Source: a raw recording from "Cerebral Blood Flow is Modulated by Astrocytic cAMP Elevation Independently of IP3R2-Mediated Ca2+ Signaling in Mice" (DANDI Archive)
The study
Astrocytes wrap the brain's blood vessels. The authors ask whether a rise in astrocyte cAMP changes vessel diameter, and whether that needs calcium release through the IP3 receptor type 2. In the test mice, cortical astrocytes carry bPAC, a bacterial enzyme that makes cAMP under blue light.

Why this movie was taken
It is one of many recordings and belongs to the control group compared with the bPAC mice, with blue pulses of different lengths. Female C57BL/6j mouse, 11 weeks, ketamine-xylazine anaesthesia; somatosensory cortex from above, one-photon macroscope. Astrocytes express Pink Flamindo, brighter as cAMP rises; vessels are dark and single cells are not resolved. Left: fluorescence. Right: smoothed change from the first 18 s (mid-grey none, white brighter, black dimmer; -12% to +12%). Blue light is on from 18.9 to 21.9 s; the even flash then is light leaking into the camera. The clip is an excerpt, 0 to 119.2 s, about 0.8 s per frame (4 raw frames averaged). Blood volume, movement and bleaching also change brightness; motion and bleaching are not corrected. Scale not recorded; the view may be rotated or mirrored.

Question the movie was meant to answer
Does brightness over the cortex or along the vessels change after a 3 s blue pulse in a control mouse, and if so where and when?

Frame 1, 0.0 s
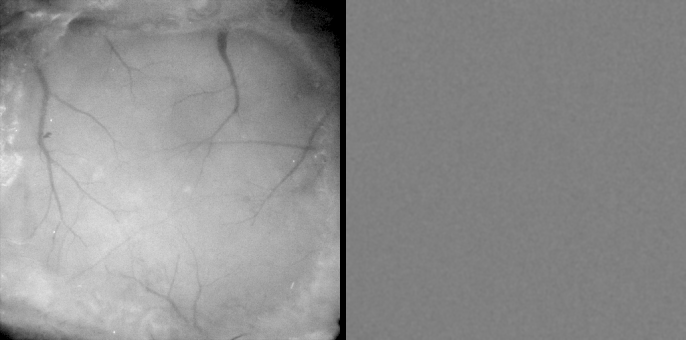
Astrocytes tile this patch of somatosensory cortex and press their endfeet against its vessels, which places them to influence the smooth muscle that sets arteriolar diameter. Inside them, adenylyl cyclases make cAMP, typically in response to noradrenaline and other Gs-coupled signals, and phosphodiesterases break it down. Pink Flamindo reports the balance, pooled here over many cells as a diffuse glow. Surface vessels stand out as dark, tapering trees because haemoglobin absorbs light and blood carries no sensor; they enter from the margins of the window and branch toward its middle. I cannot separate arteries from veins with confidence by shape alone.

In bPAC mice, blue light would drive astrocytic cAMP directly. As a control, this animal presumably lacks that enzyme, so the pulse tests what light itself does: sensor photophysics, mild heating, or a vascular response that changes how much blood screens the astrocytes. Ketamine-xylazine probably lowers noradrenergic drive, since xylazine is an α2 agonist, so spontaneous cAMP surges may be rare.

The cortex is now at rest, about 19 s before the light. The change map is uniformly near zero, with only fine grain and no vessel outlines, so neither astrocyte cAMP nor blood volume departs detectably from baseline. Sensor brightness differs between regions, but expression, depth and illumination could explain that without differences in cAMP.

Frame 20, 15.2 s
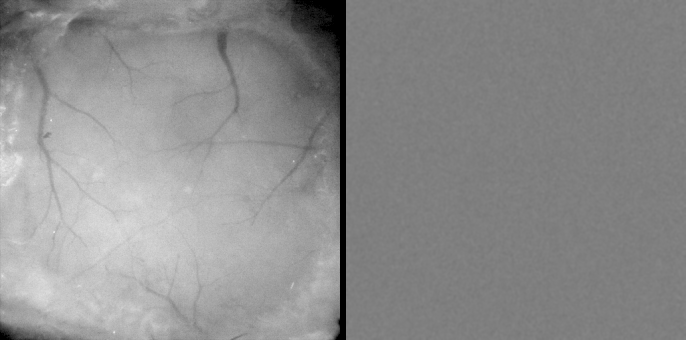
The cortex stays at rest through these 15 s: cAMP synthesis and breakdown in the astrocytes remain balanced as far as Pink Flamindo can report, and the change map keeps only its fine grain, with no patch or wave and a mean within about 0.1% of zero. The surface vessels keep their course and apparent width and leave no outlines in the map, so no sizeable diameter change is under way. The whole preparation does creep sideways, but so far by only about 1% of the upper trunk's width, too little to mark the map.

This steadiness fits the low noradrenergic drive I guessed at under xylazine, but does not prove it. The map compares each moment with the average of this same period, so a near-zero reading shows stability, not a low cAMP level. Small vasomotion, or brief signals in single astrocytes, could also be lost in the pooled glow. Bleaching is too slight to see so far. A change of a few percent after the pulse, about 4 s away, should therefore stand out.

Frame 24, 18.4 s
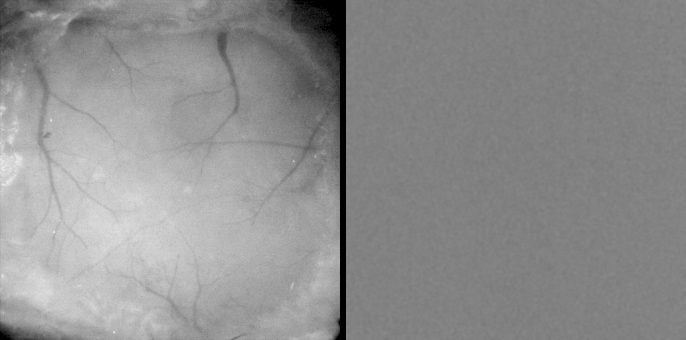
The cortex did not visibly change in these last 3 s before the pulse: astrocyte cAMP, as Pink Flamindo reports it, and the blood screening it both hold at baseline. The change map still shows only grain that reshuffles from moment to moment, and no arterial or venous branch appears in it as a line or paired edges, as a widening vessel or a larger shift would produce. The slow sideways creep of the preparation continues, little more than 1% of the upper trunk's width since the start, so it predates the light.

With about half a second left before the light, the astrocytes show no surge or slow trend that could carry over and pass for a light response. The baseline is drawn from nearly this same period, so the near-zero reading is partly built in; the stronger evidence is the lack of any pattern along the vessels or across the tissue. During the pulse itself, leaked light will hide the sensor, so the first interpretable biology comes after 21.9 s.

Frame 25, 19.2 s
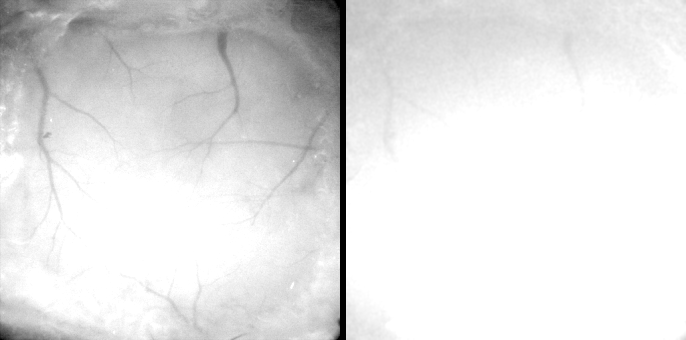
The cortex is now under the blue light, and the astrocytes' cAMP cannot be read. The brightness jumps past the map's +12% limit over most of the window within a single frame, too fast and too broad for a pooled rise in cAMP, which would normally build over seconds. This is leaked blue light, possibly with some blue-excited fluorescence from the tissue.

The flash is less even than described: it is strongest over the middle and lower cortex and weaker toward the upper margin, probably following the illumination, so the astrocytes and vessels may not all receive the same dose. Where the map is not saturated, the large vessels gain proportionally less than the tissue beside them. Blood probably absorbs part of this added light as it passes through the tissue; the lines need not mean dilation, and the vessels that remain visible keep their course and apparent width. Any early vascular or sensor response stays hidden until the light ends.

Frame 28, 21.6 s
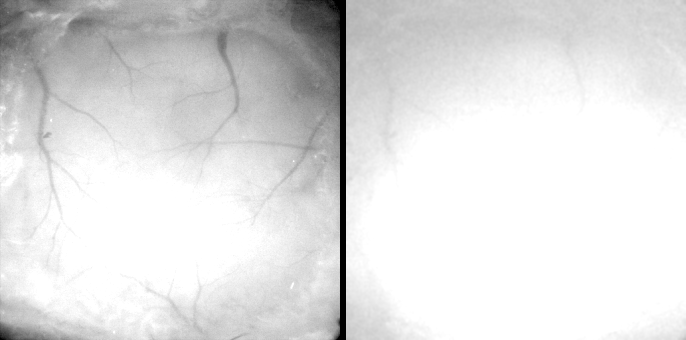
The cortex is still under the blue light, so astrocyte cAMP remains unreadable, and no vascular response shows where vessels can still be followed. The added brightness spreads further over the window for the two middle frames, then shrinks back by 21.6 s. That rise and fall probably does not reflect cAMP climbing and being broken down: the first and last of these frames likely average lit and unlit raw images, and the whole field falls together within one frame, faster than phosphodiesterases would be expected to clear cAMP from so many astrocytes. Averaging cannot explain the small further gain of about 0.3 to 0.5% between the two fully lit middle frames, seen where the image is not overexposed; sensor photoactivation building up under the light, or a drifting lamp, could.

The large vessels keep their course and apparent width and still gain less than the tissue beside them, without the lines broadening. This supports absorption by blood rather than dilation, and argues against a large early diameter change there. The overexposed middle of the cortex hides its finer branches, so a small or local response could be missed until the light ends.

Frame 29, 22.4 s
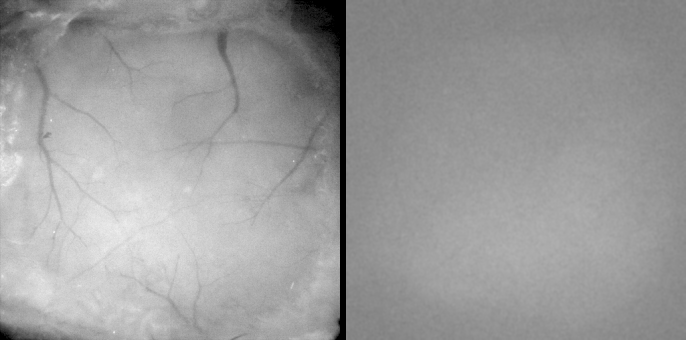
The cortex is readable again with the blue light off, and the astrocytes' Pink Flamindo signal has not fully returned to baseline. Most of the flash vanishes within one frame, confirming that it was mainly leaked light, but a smooth excess of a few percent remains, strongest over the middle and lower cortex and weaker toward the margins.

That broad shape resembles the flash itself, so the excess probably follows light dose. Pink Flamindo is built on mApple, and other mApple-based sensors can brighten briefly after blue light without binding their ligand; such photoactivation is my leading guess. A real cAMP rise in the astrocytes, or a last trace of leaked light in this averaged frame, remains possible.

Less blood screening the astrocytes seems less likely: the fine branches hidden by the flash reappear, the larger vessels keep their apparent width, and none leaves an outline in the map. How the excess decays should help separate these explanations.

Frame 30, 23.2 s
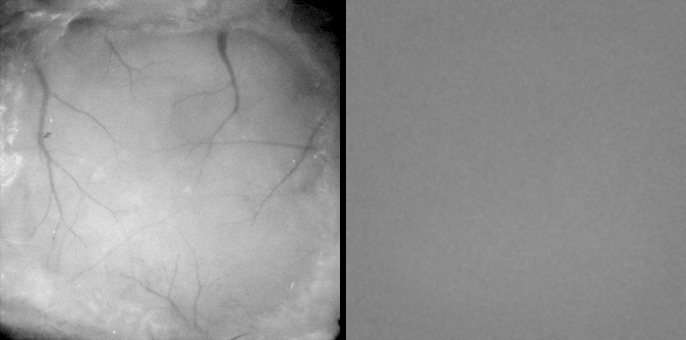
The astrocytes' Pink Flamindo signal has nearly returned to baseline: the broad excess falls from roughly 3% to about 1% or less in 0.8 s, and what remains is still slightly stronger over the middle and lower cortex. It fades in place, without spreading or contracting toward any vessel.

This fast, uniform decay weakens the idea of a real cAMP rise, because phosphodiesterases acting across so many astrocytes, followed by release of cAMP from the sensor, would probably take many seconds. It fits a photoactivated mApple-type chromophore relaxing in the dark. A trace of leaked light could have added to the earlier frame, but should not explain the faint remainder more than a second after the pulse.

The vessels keep their course and apparent width and leave no clear outlines in the map, so no vascular response is visible yet. A slower dilation or constriction could still follow, since blood flow responses often develop over several seconds.

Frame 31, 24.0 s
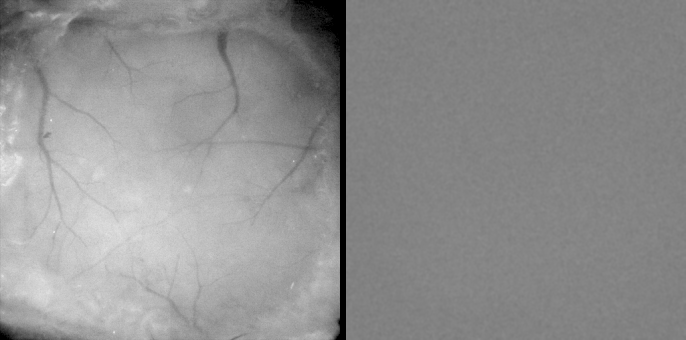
The astrocytes' Pink Flamindo signal is now close to its pre-pulse level, about 2 s after the light ended. The remaining excess over the middle and lower cortex drops by roughly another half percent, leaving about half a percent at most, and the map is almost as flat as it was at rest. The steps shrink from one frame to the next, as expected of a relaxation that is nearly finished, with a time constant of roughly 0.7 s.

This continues to favour a photoactivated sensor chromophore recovering in the dark. If the pulse had raised cAMP across these astrocytes, the signal would more likely have persisted or kept climbing after the light. A very small cAMP change could still hide in what is left.

The surface vessels keep their course and apparent width and leave no lines or paired edges in the map, so no dilation or constriction is evident. The sideways creep that began before the light goes on at the same pace, still under 2% of the upper trunk's width. Two seconds is early for a vascular response, so a slower one remains open.

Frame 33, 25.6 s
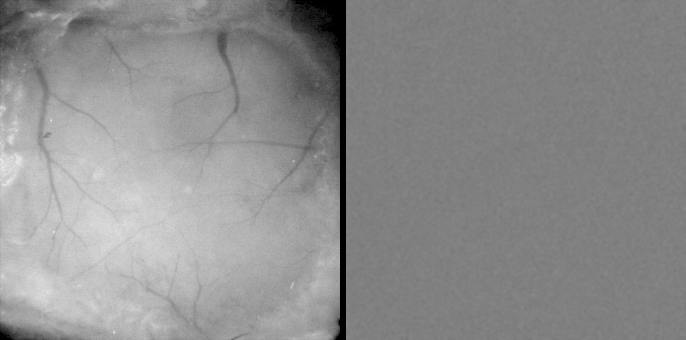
The astrocytes' Pink Flamindo signal is back at its pre-pulse level within what this map can resolve, nearly 4 s after the light. The faint excess over the middle and lower cortex fades by 24.8 s and does not return at 25.6 s, leaving the same fine grain as at rest. The whole afterglow therefore lasted only about 2 to 3 s, was strongest where the flash was strongest, and left no lasting step.

That completes the course expected of a photoactivated sensor chromophore relaxing in the dark, and makes a sustained, light-driven cAMP rise across these astrocytes unlikely. A small decrease in signal, from bleaching or extra blood screening the tissue, could partly offset a small rise, so equal brightness does not prove unchanged cAMP.

The surface vessels keep their course and apparent width, with no convincing lines in the map. A sizeable fast dilation now looks less likely, but a slower or smaller one remains possible over the coming seconds.

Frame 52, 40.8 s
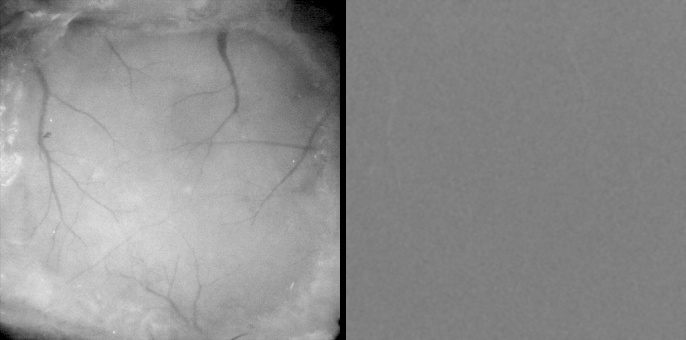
The astrocytes' Pink Flamindo signal stays at its pre-pulse level through 19 s after the light, with no patch, wave or rebound, so a delayed cAMP rise across this cortex is now also unlikely. What does change is along the vessels: a faint bright edge, growing slowly out of the noise and visible by about 36 s, marks the large upper trunk and then the trunk on the opposite flank. It is only about 0.3 to 0.4% brighter than the neighbouring tissue, with a weaker dark edge of 0.1 to 0.25% on the other side of each trunk.

This is mainly sideways drift of the whole preparation, now about 3% of the upper trunk's width. The drift has run at the same pace since before the light, so the lines mark when it became visible, not the start of a response. The vessel running along the drift shows no line, as expected.

Neither trunk widens; the upper one measures about 1% narrower, close to what I can resolve. Blue light can dilate arterioles, though not veins, in mice without light-sensitive proteins under the same anaesthesia (PMC5290324). These trunks show no such dilation, but I cannot tell whether they are arteries.

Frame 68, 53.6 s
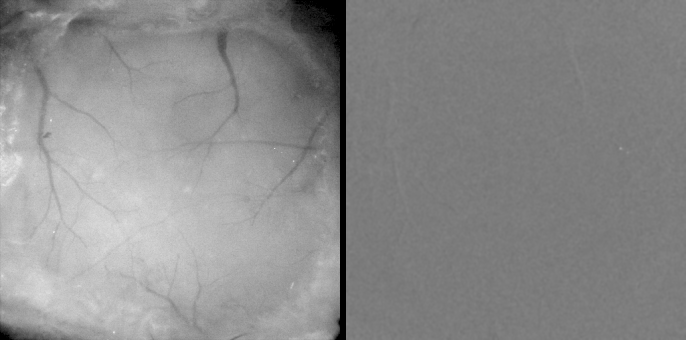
The cortex still shows no cAMP rise 32 s after the light: the Pink Flamindo signal across the astrocytes has slipped 0.3 to 0.4% below baseline over the middle and lower window, with no patch or wave. Slow bleaching, or slightly more blood screening the tissue, could account for so small a loss, as could a slight fall in cAMP.

The edges along the two large trunks grow steadily, to about 0.5% above the neighbouring tissue; their coming and going between single frames is mostly noise. On each trunk the bright line follows one flank, and averaging neighbouring frames shows a dark partner of 0.2 to 0.4% on the opposite flank. That pairing is the mark of sideways drift, now about 4% of the upper trunk's width and unchanged in pace since before the light. Neither trunk widens, and each measures within about 1% of its resting width, so neither dilation nor a clear constriction is supported. Nothing along the vessels is timed to the pulse.

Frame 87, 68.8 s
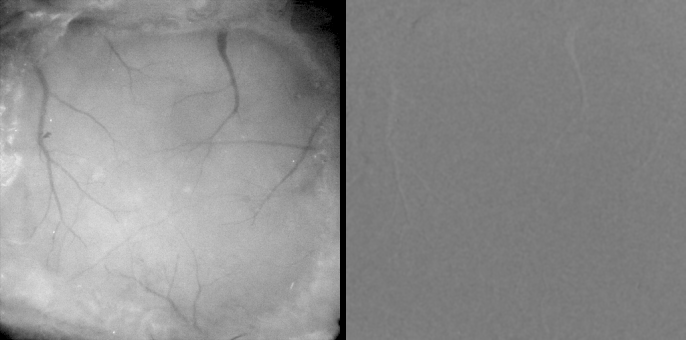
The preparation keeps drifting sideways while the astrocytes' Pink Flamindo signal shows no rise, patch or wave 47 s after the pulse. Tissue between the vessels lies 0.3 to 0.5% below baseline, as slow bleaching could produce.

The drift, now about 5% of the upper trunk's width, explains most of the vascular lines: bright edges of 0.6 to 0.7% on both trunks face dark edges of 0.2 to 0.5% on their other side, and side branches are faintly marked too. The vessel running along the drift shows almost none. The upper trunk nevertheless looks brighter across more of its width. Allowing for the shift, its middle gains only about 0.2 to 0.3% relative to the tissue, and its dark profile is 2 to 3% shallower and narrower.

That small remainder could come from slight constriction or less blood in the trunk, a focus change, or bleaching that costs the brighter tissue more signal than the vessel. No vessel widens, and the change is slow and not timed to the light. Astrocyte cAMP signalling around these vessels is not resolved.

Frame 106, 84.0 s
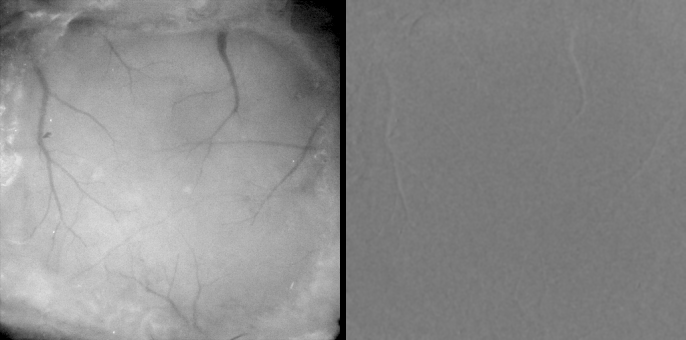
The preparation continues its sideways drift, and the astrocytes' Pink Flamindo signal shows no rise, patch or wave 62 s after the pulse. Tissue between the vessels lies about half a percent below baseline, as slow bleaching could produce.

The vascular lines grow in step with the drift, which now reaches about 6% of the upper trunk's width. At 84.0 s the bright edges on the two trunks stand about 0.7 to 0.9% above the tissue, with dark partners of 0.3 to 0.5%. The upper trunk's lower branch and the oblique vessel near the far flank carry fainter versions, and the crossing vessel, lying along the drift, carries almost none. Paired edges of this kind show displacement, not constriction.

The upper trunk also stays slightly filled in, by about 0.3% relative to tissue, and its profile remains 2 to 3% narrower and shallower. Slightly less blood or tone-driven narrowing could do this, but so could uneven bleaching or focus. No vessel widens, and nothing here is timed to the light.

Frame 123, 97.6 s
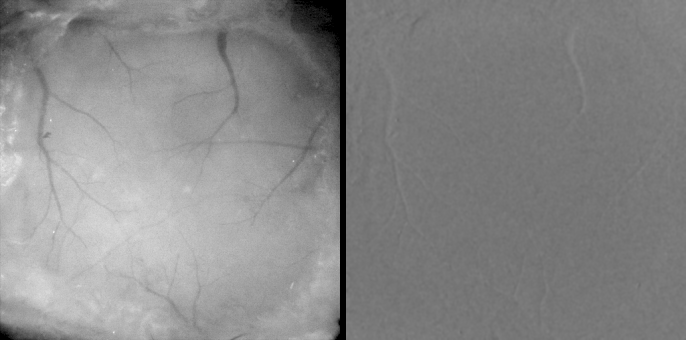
The preparation sits displaced sideways from its baseline position, while the astrocytes' Pink Flamindo signal shows no rise, patch or wave 76 s after the pulse. Tissue over the middle and lower cortex has slipped further, to about 0.9% below baseline from roughly 0.7% at 88 s. Bleaching could contribute, but so uneven a fall also suggests small changes in illumination or in blood screening the tissue; a slight cAMP fall cannot be excluded.

The lines along the two large trunks keep growing with the drift, now about 7% of the upper trunk's width. Their bright edges stand 0.8 to 1% above the tissue, with dark partners of 0.4 to 0.7%, and faint paired lines also mark side branches and the small vessel tree near the lower margin. The bone edge near the upper margin shows the same relief, and the crossing vessel still leaves no clear line. The bone shifts as far as the vessels, so the head or the microscope has probably moved, rather than the brain inside the skull. Slightly lower blood content may add to the trunks' signal, but no vessel widens and a light-timed vascular response remains unsupported.

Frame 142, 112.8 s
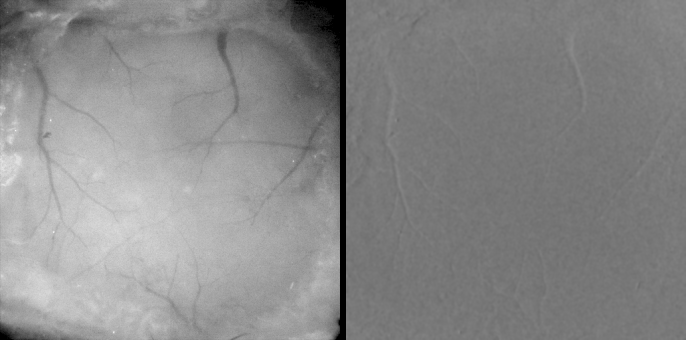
The preparation still sits displaced sideways, and the astrocytes give no sign of a late cAMP response 91 s after the pulse: Pink Flamindo shows no rise, patch or wave. Tissue over the middle and lower cortex has levelled off about 0.9% below baseline, with bleaching the simplest cause.

The vascular lines mark more branches by 105.6 to 112.8 s, including the small vessel near the upper margin and the oblique side branch of the flank trunk. Their bright edges on the trunks stand about 1 to 1.1% above the tissue. Below its bend, the flank trunk has a dark edge nearly as strong as its bright one, and the dark debris, the bright speck beside it and the bone margin have all moved by the same distance, about 8% of the upper trunk's width. None of these can constrict, so movement explains most of the pattern. The crossing vessel, running roughly along the drift direction, still leaves no clear line.

Beyond the shift, the upper trunk is filled in by about 0.4% relative to tissue, with a profile some 4% shallower and 2 to 3% narrower. Slightly lower blood content could add this much, but uneven bleaching or focus could too.

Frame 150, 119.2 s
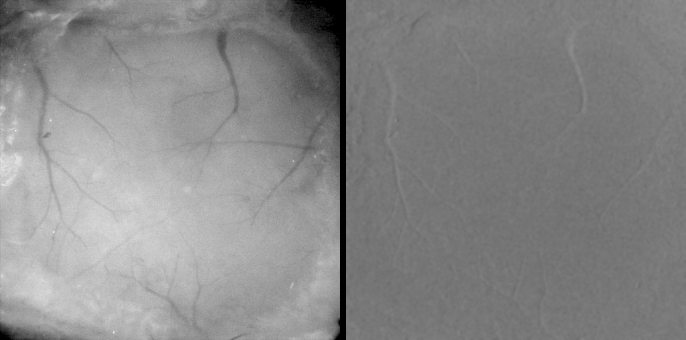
The cortex did not change in kind over these last 6 s: astrocytes show no cAMP rise, patch or wave 97 s after the pulse, and tissue over the middle and lower window lies about 0.9 to 1% below baseline, as bleaching could largely produce.

The vascular lines are at their strongest, with bright edges about 1.1 to 1.2% above the tissue on both large trunks and weaker ones on the side branches and the oblique vessel near the far flank. Averaging these frames brings out dark partners of 0.4 to 0.8%, so the shift of the whole preparation, about 8% of the upper trunk's width, accounts for most of the pattern. The upper trunk's profile is also about 4% shallower and 2 to 3% narrower than at rest. That leaves room for slightly lower blood content or slight narrowing, and equally for uneven bleaching or a focus change. No vessel widens.

For this control, the only change timed to the light was the flash and its 2 to 3 s afterglow, probably sensor photoactivation. The drift behind the later vascular lines began before the pulse and kept a nearly constant pace, so those lines are not a delayed response to it.

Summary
Astrocytes surround cortical vessels with endfeet. Their cAMP reflects synthesis by adenylyl cyclases and breakdown by phosphodiesterases; Pink Flamindo reports this balance pooled over many cells, while blood in surface vessels screens the light. From 0 to 18.4 s the signal was steady, with no patch, wave or vessel outline in the change map. From 19.2 to 21.6 s leaked blue light hid the sensor. At 22.4 s a broad excess of about 3% remained, strongest where the flash had been strongest. It fell to about 1% by 23.2 s and was gone by 25.6 s (time constant about 0.7 s), faster than I would expect for cAMP clearance; sensor photoactivation is the likely cause. No later rise or wave followed. The whole preparation drifted sideways at a nearly constant pace from the first frame, reaching about 8% of the upper trunk's width. This drew paired bright and dark edges along most vessels, visible from about 36 s and growing to about 1.2% and 0.8%. Tissue sank in uneven steps to about 0.9% below baseline, perhaps largely by bleaching.

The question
The movie answers mostly. Over the cortex, the only change timed to the pulse is the flash and its 2 to 3 s afterglow over the middle and lower window (22.4 to 24.8 s). By 25.6 s the map is flat, and no cAMP-like rise appears up to 119.2 s. In a bPAC mouse from the same dataset, even a 200 ms pulse lifts the signal to nearly 10%, still climbing after the light and taking some 25 s or more to return. Signals during the pulse, in single astrocytes, or below a few tenths of a percent would be missed.

Along the vessels, the apparent brightening is mainly drift that began before the light. In the first 14 s after the pulse, neither large trunk that I could measure changes width by more than about 1%; later the upper trunk's profile becomes 2 to 3% narrower and about 4% shallower, slowly and without any timing to the pulse. Small arterioles, and whether these trunks are arteries or veins, are not resolved.

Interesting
1. The afterglow follows the flash's shape and fades in place. Pink Flamindo is built on mApple (PMC5544736), and other mApple-based sensors brighten after blue light without their ligand, one dopamine sensor recovering within about 1 s (PMC11095934). Photoactivation could therefore mimic early cAMP in bPAC mice. I am moderately sure: another control given 3 s of light shows a similar fast fall, but blue laser light alone did little in cultured cells with this sensor (PMC5544736). A cAMP-insensitive sensor mutant, with graded pulse lengths, would test it.

2. Allowing for drift, the upper trunk still fills in by about 0.4% relative to tissue. Larger vessels do something similar in other controls, including one whose view hardly moved and this mouse after a 200 ms pulse, so it is not special to this pulse. Uneven bleaching, focus or slightly less blood could cause it; confidence in a vascular cause is low. Registered frames, vessel typing by flow direction and no-light recordings would separate these.

3. Blue light alone can dilate arterioles, but not veins, in naive mice under ketamine-xylazine (PMC5290324), yet no large vessel dilates here. The dose may have been too low, or the trunks may be veins. Confidence is low. Measuring light power and imaging identified arterioles would tell.

